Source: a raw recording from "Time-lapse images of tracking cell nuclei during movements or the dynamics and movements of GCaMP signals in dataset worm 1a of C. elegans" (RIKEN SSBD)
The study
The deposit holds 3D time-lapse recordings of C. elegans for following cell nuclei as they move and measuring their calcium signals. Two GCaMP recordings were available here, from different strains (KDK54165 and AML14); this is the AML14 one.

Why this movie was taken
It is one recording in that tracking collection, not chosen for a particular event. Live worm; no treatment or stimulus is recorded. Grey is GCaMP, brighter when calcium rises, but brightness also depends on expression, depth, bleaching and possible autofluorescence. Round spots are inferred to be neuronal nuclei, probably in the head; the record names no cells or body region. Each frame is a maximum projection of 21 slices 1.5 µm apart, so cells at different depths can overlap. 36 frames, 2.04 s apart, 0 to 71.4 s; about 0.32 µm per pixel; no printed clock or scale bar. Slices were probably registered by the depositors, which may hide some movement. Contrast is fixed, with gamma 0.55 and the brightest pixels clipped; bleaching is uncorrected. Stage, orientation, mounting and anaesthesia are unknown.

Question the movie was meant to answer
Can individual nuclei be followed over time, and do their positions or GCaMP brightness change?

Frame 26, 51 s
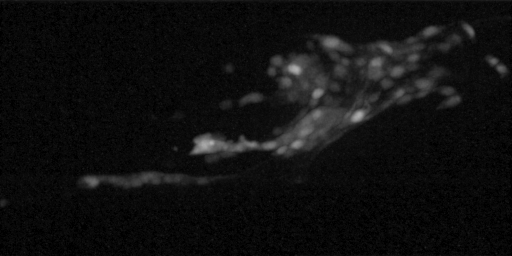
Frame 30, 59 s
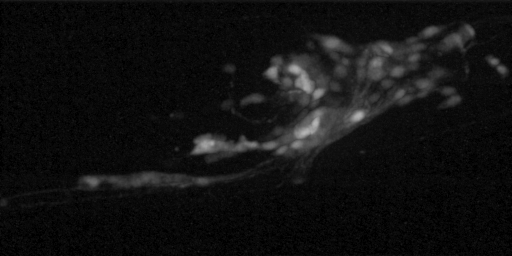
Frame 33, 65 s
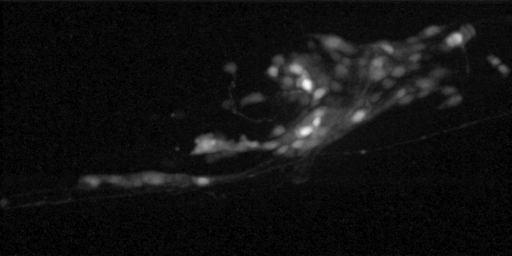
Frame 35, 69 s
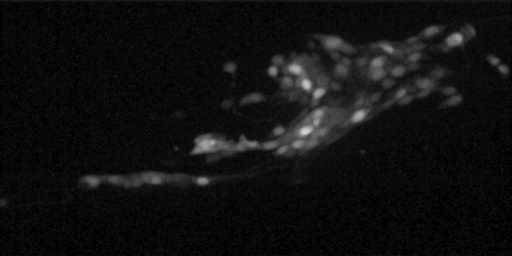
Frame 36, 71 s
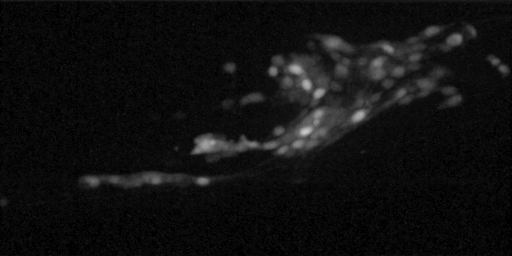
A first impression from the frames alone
Calcium signal shrinks from an angular cell body to a round nucleus within about 4 s. Frames: the outer-edge cell is broad and angular at 59 s and compact by 63 s, and the cluster band condenses likewise. Inference: GCaMP leaks outside the nucleus, and the movie separates a quick cytoplasmic phase from a longer nuclear one. Established caveat: nuclear calcium usually follows cytoplasm closely, so reporter amount or binding kinetics may exaggerate the difference.

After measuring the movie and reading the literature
Worm nuclei stay lit after cell bodies dim
In one burst of activity in one worm's head, the calcium glow around 13 of 14 responding nerve-cell spots faded relative to the glow at their centres, so one angular cell seemed to shrink to a dot; the likeliest cause, not tested here, is the reporter being concentrated in the nucleus.

What cannot be tested comes first. There is one event in one worm; no nuclear marker channel, no separate slices and no second movie were available. Cause is therefore untested.

The strain drives GCaMP6s with a nuclear localisation signal in all neurons. From 57 s a burst lights several cells, the nerve ring and long processes, so some reporter is outside nuclei.

The first reader's description of the outer-edge cell is right. It is a flat triangle at 59 s, 128 pixels in area, and a compact spot of 77 pixels at 63 s. It shrinks at a fixed threshold too, while its peak is 23.1, 23.2 and 20.7 in those three frames. Its left corner loses 77% of its rise in one 2 s interval, while the core keeps about 90%. For the inner band the description holds only relative to its own peak: at a fixed threshold the band first grows, because its core is still brightening.

How general is this? Picking spots from the resting image, which does not depend on the event, 13 of 14 responding spots have relatively more surrounding signal early than late. Picking in the first five frames gives 10 of 11. Picking at 59 s gives only 17 of 26, perhaps because such spots include cytoplasm and neurites. At equal core brightness, the surround is brighter on the rise in 5 of 6 resting-image spots; the tip cell disagrees. One of seven hand-chosen cells also fails.

Could projection have made it? A simulated cell with equal time courses in both parts, projected over 21 slices, keeps its area; only a faster rim shrinks it. Overlap with other cells or neurites at other depths is not covered by that test and remains a real rival for the band. Jitter does not remove the corner's drop.

The reading of a brief cytoplasmic and a longer nuclear signal is likely for the outer cell (0.8) and moderately likely as a common feature of this event (0.65). It does not show a special nuclear calcium phase. A reporter concentrated in the nucleus may hold calcium and prolong the signal, and GCaMP can lag calcium (shown for GCaMP2). In hippocampal neurons calcium crossed the nuclear envelope without measurable delay.

The source paper used the recording to test tracking; a caption lists a video of it, and the passages found do not discuss this. The nearest opened paper reports RIA signals in neurites and cell body but not the nucleus. What is left as new is the timing difference seen here, with its cause open.

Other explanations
1. A separate overlapping neuron makes the angular outline. For: projection, crowded tissue. Against: the triangle encloses the resting spot; halos fade first around most responding spots. Outer cell about 0.1; parts of the band about 0.3. Needs z-slices: not run.
2. Neurites beside the cells supply the early halo. For: nerve-ring processes have the same brief course. Against: away from ring and ventral cells, 8 of 8 baseline-picked spots still show it; that exclusion is by coarse position only. Outer cell about 0.05; band about 0.4.
3. Motion or focus shift at frame 30. For: 1-2 px jitter. Against: outer-cell peak unchanged while area falls by a third or more; a box free to shift still shows a 2.4- to 2.8-fold drop. About 0.05; a focus shift is not directly testable.
4. Display, saturation, dimming or maximum projection. A simulated 21-slice cell whose rim and nucleus share the observed core time course, projected the same way, keeps its area (108.6 to 107.4 px), while a fast rim gives 109 to 69 px in one frame. This is an idealised isolated cell. About 0.02.
5. GCaMP moving into the nucleus. Against: the corner drops in 2 s with no core gain. Below 0.02.

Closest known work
NEAREST: PMC5142811 (opened, passages). Pan-neuronal nuclear G-GECO in C. elegans. Same: whole-head nuclear reporter; says RIA signals occur in neurites and cell body but not in the nucleus. Differs: absence in one neuron type, no time difference within a cell. Left as new: in one event, a fading halo around a longer-lit core, in a strain with nominally nuclear reporter.
PMC1950097 (opened): hippocampal neurons, calcium uncaging; nuclear and cytoplasmic signals had virtually identical size and speed, with no measurable envelope delay. Same question, opposite result; different cells and method.
PMC2262942 (opened): GCaMP2 slower than a calcium dye in the same neurons (decay half-time 458 versus 254 ms). Supports reporter lag; not a compartment test.
PMC10542313 (opened): cytosolic, nuclear and membrane GCaMP for C. elegans; no within-cell comparison in passages found.
PMC10765503 (opened): dual-colour nuclear and cytosolic imaging, in-phase on a circadian scale.
PMC5436637 (opened): AML14 genotype; measures signal close to nuclei.
PMC5904127, PMC11228852, PMC3752646: opened; no matching kinetics in passages found.
Slower nuclear than cytosolic GCaMP in zebrafish is recalled, not verified.

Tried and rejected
18 of 20 is no longer used as the main count: picking spots in late frames favours it. Picking at frame 30 gives 17 of 26. Fixed sectors on the outer cell: the cell shifts 1-2 px and one sector rose at frame 31 (10.0 versus 8.5). Template fit: negative late residuals (-0.35 at frame 36), so its fractions are not used. Bleed-corrected rims are forced to zero at frame 36. Fixed-threshold areas do not show simple shrinkage in the band, ventral, left, cord or tip cells, which are still brightening; some of those areas at dim frames are meaningless (whole-background values). Area above 60% of peak changes little in the left and cord cells (53 to 41, 53 to 45 px). No other movie could be opened. Ten searches found no direct within-neuron comparison in C. elegans.

